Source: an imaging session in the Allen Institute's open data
# A few cells at the top of visual cortex tire of a repeated film, while the rest keep reporting it

This mouse ran for 76 minutes almost without a break. It was moving 99% of the time, at a median of 27 cm/s, and covered about 1.3 km. The switch between resting and running, which usually has a large effect on mouse visual cortex, was therefore nearly absent, and two quieter influences stood out.

One was repetition. When the same film played twenty times, the population as a whole did not weaken. About twenty cells near the surface lost more than half their signal and regained it when new footage arrived. The other was pace. When the mouse abruptly ran faster, total activity hardly moved, but individual neurons changed how strongly they answered particular moments of the film.

## The circuit and the experiment

Primary visual cortex receives the image from the thalamus, chiefly in layer 4, and passes it up to layers 2 and 3. Most neurons there are excitatory and respond to particular features in a small part of the visual field. Layer 1, on top, holds only scattered inhibitory neurons. They sit among axons that bring feedback from other areas and signals about the animal's state.

The mouse was a five-month-old male whose neurons, excitatory and inhibitory alike, made the calcium indicator jGCaMP8s in a form held in the cell body. A two-photon microscope followed 2,044 neurons about eleven times a second, in eight planes 400 µm wide and nominally 40 to 320 µm deep. The top plane had the scattered cell bodies typical of layer 1. The bottom plane had larger cells than the middle ones and may reach layer 5. Activity is given as ΔF/F, the fractional rise of fluorescence above a cell's baseline.

This was a passive viewing session from a learning study, with no task and no reward. The mouse, head fixed above a running disc, watched 26 minutes of clips shown once each. One 81-second film then played twenty times in a row, followed by 24 more minutes of clips shown once. "New" here means new within the session. The pictures and eye measurements were not available, and no cell's type was identified. All numbers come from this one session.

## Superficial cells fade with repetition and return with new footage

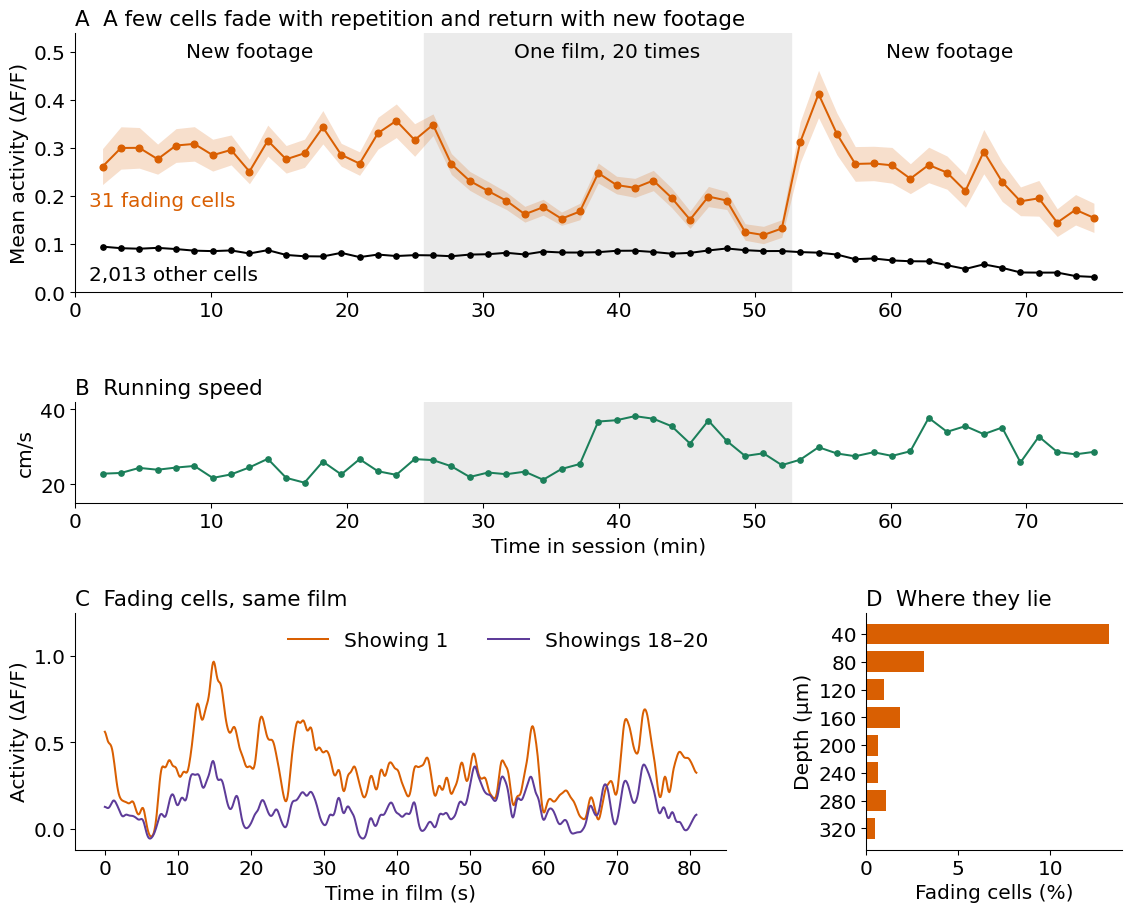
Thirty-one cells, 1.5% of the population, lost more than 0.1 ΔF/F between the first showing of the film and showings five to nine. Through the preceding 26 minutes of changing footage they had held steady at about 0.30. They averaged 0.35 on the first showing, 0.27 on the second and 0.17 on showings five to nine, a decline with a time constant of about two showings. By the last three showings they were down to 0.13. The other 2,013 cells averaged near 0.08 throughout the repeats. Thirteen of them gained more than 0.1 with repetition, and among smaller changes rises were at least as common as falls.

Any large population will contain some cells that decline by chance, so the real test is what the fading cells did later. When new footage resumed, they jumped within a second and averaged 0.35 over the next four minutes. Their estimated spiking rose 1.9-fold, while that of the other cells changed by 1%.

The fading cells made up 13% of the top plane, 3% of the plane at 80 µm and 1% of the deeper planes. Their core was 19 cells that were active almost continuously, unlike the typical cell with its rare bursts. These 19 all lay within 160 µm of the surface, and every one rebounded, on average from 0.11 to 0.48. Only one of the other twelve rebounded clearly. The 14 bright cell bodies of the top plane, taken without regard to fading, told the same story: 0.22 on the first showing, 0.08 on the last three, and 0.31 with new footage.

Running speed does not explain this. The mouse ran at 26.5 cm/s on the first showing, 27 on the last three and 28 afterwards. Nor does a shift of focus. At the return of new footage the fading cells brightened by 14%, while their neighbours and the surrounding mesh of fibres, the neuropil, changed by less than 1%.

Over the final twenty minutes the fading cells sank again, to 0.15, despite the new footage. This time the other cells fell too, to 0.03. Most planes dimmed by 4 to 11%, so drifting focus or bleaching probably accounts for at least part of this late decline.

The fading cells are not pure novelty detectors. They followed the film's ups and downs on early and late showings alike, and fell quiet when no film was playing. When the mouse sped up on the tenth showing, 28 of the 31 recovered somewhat, lifting the group from 0.17 to 0.23. A later speed-up, during new footage, brought no clear rise.

Position and continuous activity suggest that the core cells are inhibitory, and other work offers candidates. Interneurons that make the peptide VIP are driven by novel images and suppressed by familiar ones after training (Garrett and colleagues, eLife, 2020). Chandelier cells, at the border of layers 1 and 2, follow arousal and lose visual responses after repeated exposure to a virtual corridor (Seignette and colleagues, eLife, 2024). Here a similar decline took minutes and needed no training.

My guess is that these cells combine visual drive with an alerting input that wanes as the film becomes predictable. The other cells hint at such a shared state: their total held, but one component of their pattern, carrying 9% of the differences between showings, moved with the fading cells (correlation 0.75). Adaptation of inputs to that particular film is also possible, although it would have to spare most neighbouring cells. Without the pupil, recognition of the film cannot be separated from a general loss of arousal.

## With a change of pace, cells favour different moments

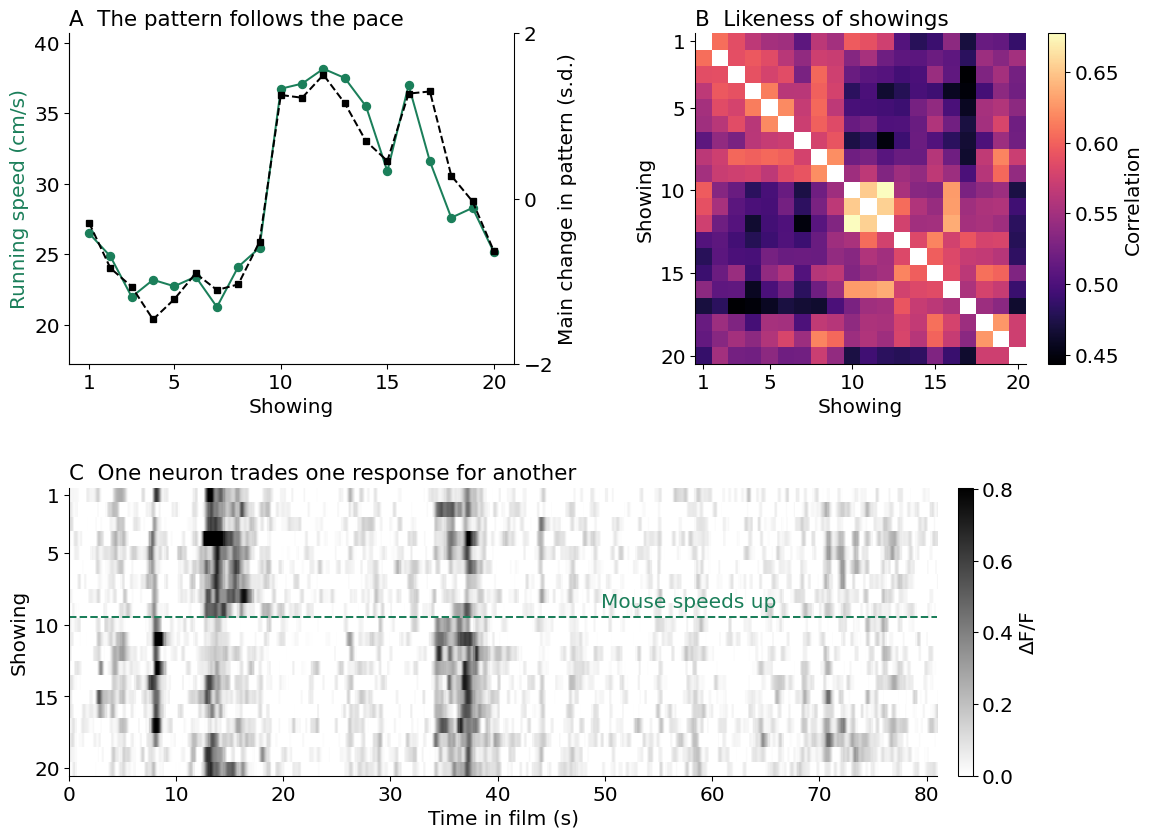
The mouse averaged 24 cm/s over the first nine showings. Early in the tenth it sped up, averaged 37 cm/s on its six fastest showings, and slowed again towards the end. Starting to run is known to strengthen visual responses considerably. Running faster did little of that here: estimated spiking rose by only 3%.

The pattern of activity changed, however. The largest single component of the differences between showings, carrying 13% of their variance, followed running speed with a correlation of 0.96. It stepped up on the tenth showing, dipped with the pace on the fifteenth, and had returned most of the way by the twentieth. Two slow showings resembled each other with a correlation of 0.58 and two fast ones with 0.60, but a slow and a fast one reached only 0.51.

Elapsed time mattered too, but less. Differences in speed accounted for 41% of the variation in likeness between showings, time for 24%, and both together for 56%. Much of what would pass for steady drift was, in this one fast spell, a largely reversible change that went with behaviour. The pattern followed second-to-second speed only weakly (correlation 0.2 to 0.3), so it may reflect a lasting state that accompanies fast running.

Cells did not simply turn their responses up or down. Giving every cell its own change in baseline and gain explained only a third of the repeatable difference between fast and slow showings. The rest belonged to particular moments. Of 8,379 response peaks, 9% grew and 4% shrank significantly, against about 2% in total by chance. Eighty-one cells had one peak that grew and another that shrank, more than ten times the chance rate. The neuron in the figure, a clear example, lost most of its response at 14 seconds, strengthened those at 8 and 37 seconds, and recovered the first as the mouse slowed. Responses to separate moments of a film are known to vary independently over weeks (Xia and colleagues, Nature Communications, 2021). Here they did so from one showing to the next.

The brain did move slightly with pace, but a cell slipping out of focus would lose all its responses together. The link to speed was also just as strong in the 1,037 cells with the steadiest resting brightness.

One guess is that the eye sat differently during fast running, so that each neuron saw a slightly different piece of the film. The evidence for this is mixed. The coarse map of neuropil activity slid roughly 8 µm across the cortex between slow and fast showings, in step with speed (correlation 0.85), as a small shift of gaze would predict. The size of that slide is uncertain, and it was less clear in the cell bodies. A wider pupil or a true change in what cells prefer remains possible.

## Thirty cells tell the time in the film

Beneath these changes the neurons were dependable. All but one followed the film more closely than chance. A typical cell's activity on two single showings correlated at 0.45, or 0.41 with the neuropil's contribution removed. Responses were brief. At depths of 80 to 200 µm, a typical cell spent only 1.4 of the 81 seconds above half its peak. At 320 µm it spent 3.9 seconds there.

Because different cells peaked at different moments, a few sufficed to identify which of 162 half-second pieces was on the screen in a held-out showing, where guessing gives 0.6%. Ten random cells were right 21% of the time, 30 cells 60%, 100 cells 87% and all cells 95%. Deep cells were individually more useful: 50 cells at 320 µm scored 83%, against 59% at 80 µm. This fits the familiar view that upper-layer cells respond only to a narrow selection of what their inputs carry, although blurrier signals at depth may contribute.

The change of pace barely disturbed this code. A readout built from slow showings scored 93% on other slow showings and 91% on fast ones. Speed itself was much more thinly represented. A readout built from the once-shown clips tracked second-by-second speed during the repeated film with a correlation of 0.38 from 100 cells and 0.70 from all of them, possibly helped by small movements of the brain.

## Cells vary together in many groups, each called up by its own scenes

Two cells' departures from their usual responses were nearly unrelated on average, with a correlation of 0.012. It fell from 0.019 for cells 25 to 50 µm apart to 0.009 beyond 300 µm. The average hides a few tight partnerships. About one pair in a thousand was strongly co-active during the once-shown clips, and these pairs also fluctuated together across repeats of the film, at 0.28.

A common rise and fall of the whole population explained only 2% of the variation between showings. Far more was shared within each moment. Knowing how one set of cells departed from its usual response predicted 21% of the variation in a separate set, using relationships from the same half-second of other showings. Relationships from five seconds away predicted under 1%. Among the slow showings alone, the same-moment figure was still 12%, so the change of pace is not the whole cause.

The partnerships themselves need not change from scene to scene. Nineteen patterns fixed for the whole film predicted only 10%, but 200 fixed patterns predicted 22%. Even relationships taken from the once-shown clips predicted 16%. The cortex seems to hold many lasting, overlapping groups, and each scene selects which of them are active and free to vary.

This shared variation slightly limits the readout of the film. Combining cells from different showings, which breaks their common fluctuations, raised accuracy from 95% to 99.6%. Part of the apparent noise thus behaves like a slightly different view of the same scene. Small eye movements would produce this, and so would recurrent connections that amplify whichever group the scene happens to drive.

## A few deep cells fill the lulls

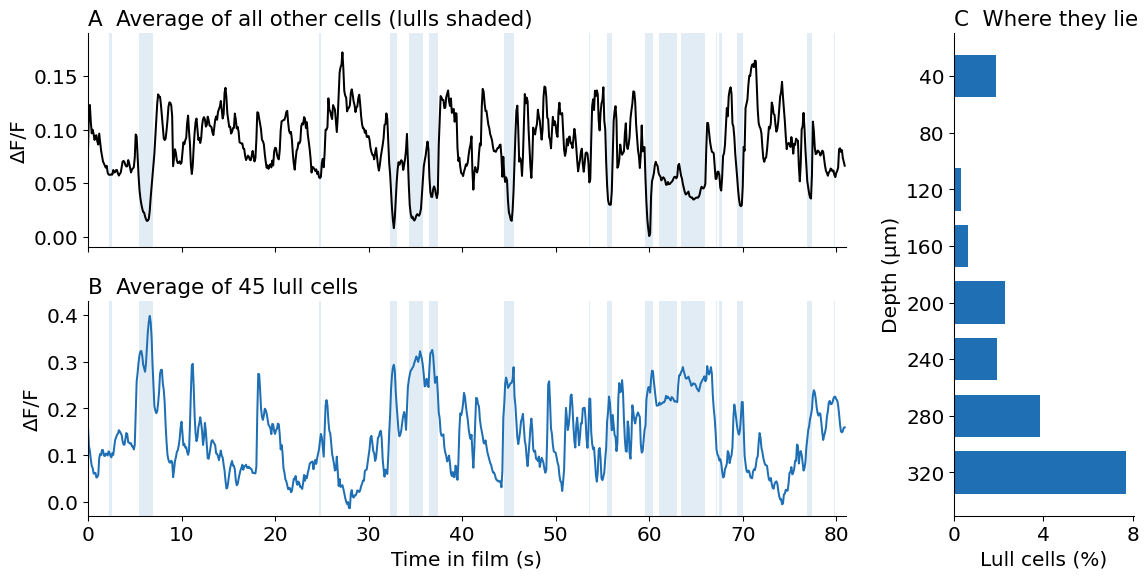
The film repeatedly let the population fall quiet, for stretches from under a second to about six seconds. Some cells were most active just then. During the once-shown clips, 45 cells (2.2%) ran against the population, where chance would give a handful. Their raw fluorescence did so too, so the opposition is not a product of subtracting background light, and it survived allowing for speed.

Forty-two of the 45 kept this habit in the repeated film, where the group's average mirrored the rest with a correlation of −0.64. They averaged 0.26 ΔF/F in the quietest tenth of the film and 0.08 in the busiest tenth. Ordinary cells went the other way, from 0.03 to 0.13. The lull cells were also more dependable than most, with a correlation of 0.61 between showings.

Their distribution was the reverse of that of the fading cells. Only 4 of 919 cells in the upper 160 µm were lull cells, against 4% at 280 µm and 8% at 320 µm. At the other extreme, 57 cells followed the population average especially closely, swinging from −0.03 to 0.30. They behaved as inhibitory cells that pool their neighbours' output would, and they included about half of the 19 core fading cells.

Only about 15 seconds were recorded without a film, too little to describe spontaneous activity. Those seconds did resemble the lulls. After the last clip, all 57 close followers and 81% of ordinary cells dimmed, while 27 of the 45 lull cells brightened. Across cells, the patterns before the first clip and after the last correlated with the lull pattern at 0.34 and 0.46. Only one in twenty arbitrary stretches of footage exceeded 0.32.

Cells that are suppressed by contrast are known in the retina, thalamus and cortex, and the lull cells may inherit such input. They could also be released when local inhibition drops. VIP interneurons prefer weak contrast (Millman and colleagues, eLife, 2020), but they are commonest in the upper layers, so they fit this depth profile poorly. Without the pictures, it remains a guess that the lulls were still or low-contrast scenes.

## The film steers the running

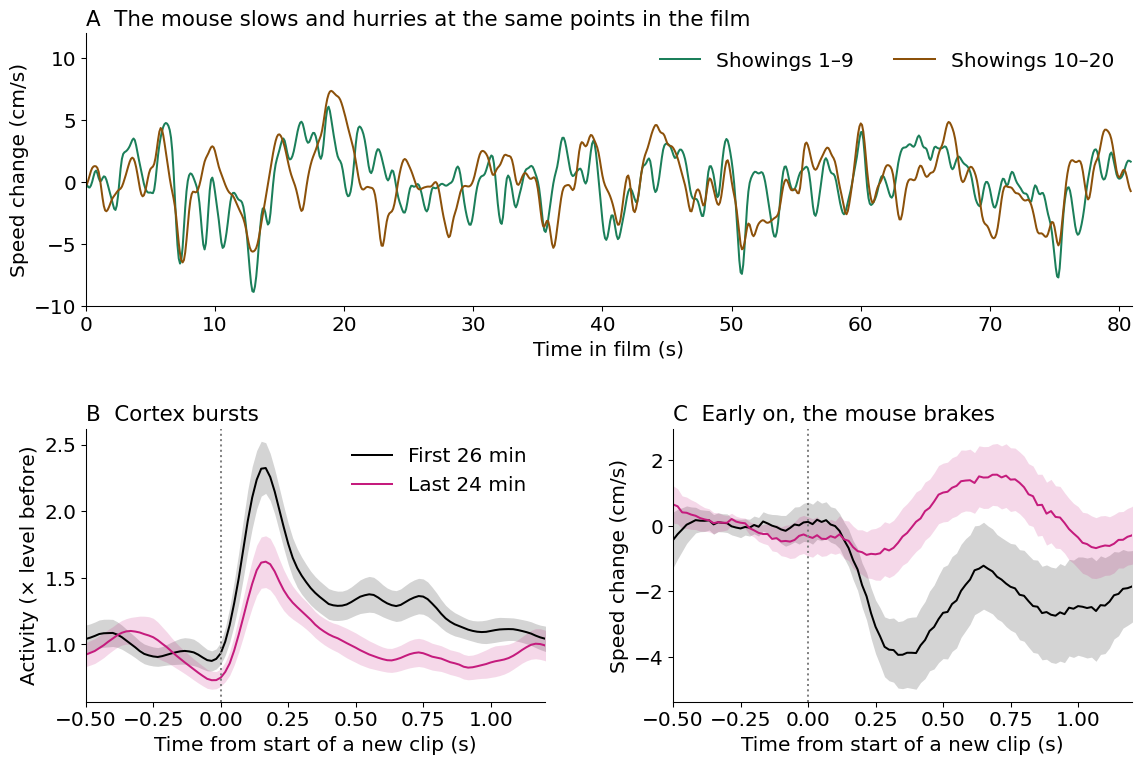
Although nothing was asked of it, the mouse slowed and hurried at the same points in the film, by up to about 7 cm/s. The effect was modest on any one pair of showings, with a correlation of 0.12, but shuffled timings never exceeded 0.03. The average speed profiles of the first nine and last eleven showings correlated at 0.50, and the effect was as strong in the later set as in the earlier. This did not create the neurons' reliability, which was unchanged after allowing for speed.

Early in the session, a cut to a new clip produced a quick sequence. Cortical activity more than doubled, peaking 0.17 seconds after the cut. The mouse then braked by 3.4 cm/s from about 25, reaching its slowest at 0.33 seconds. In the last part of the session the braking was only 0.4 cm/s.

With 27 cuts in each period that difference is borderline, and the late cortical bursts were also smaller. Large bursts anywhere in the once-shown footage give a firmer comparison. The 219 early ones were followed by a slowing of 3.0 cm/s. The 144 late ones, nearly as large, were followed by none. Braking was still at full strength in the five minutes before the repeats. During them it averaged only 0.4 cm/s, even before the mouse sped up, so faster running does not explain its loss. Each period had different footage, however, which might.

A sudden light makes running mice pause, through a pathway from visual cortex to the superior colliculus in the midbrain (Liang and colleagues, Neuron, 2015). The braking may be a mild form of that response, habituating somewhere downstream. The order of events does not show that these cortical cells caused it.

## What this adds up to

In this mouse, repetition acted on different parts of the system in different ways. Most neurons went on reporting the film at full strength, in a version that shifted with the animal's pace. A small superficial group faded within minutes and recovered when the footage changed. Braking after cortical bursts was clear only in the first 26 minutes and did not return with new footage, although the repeated film kept steering the running to its last showings. The fading cells are the clearest lead: their molecular identity, together with a record of the pupil, would help show whether the top of the cortex signals that a scene is familiar or that the animal has lost interest in it.

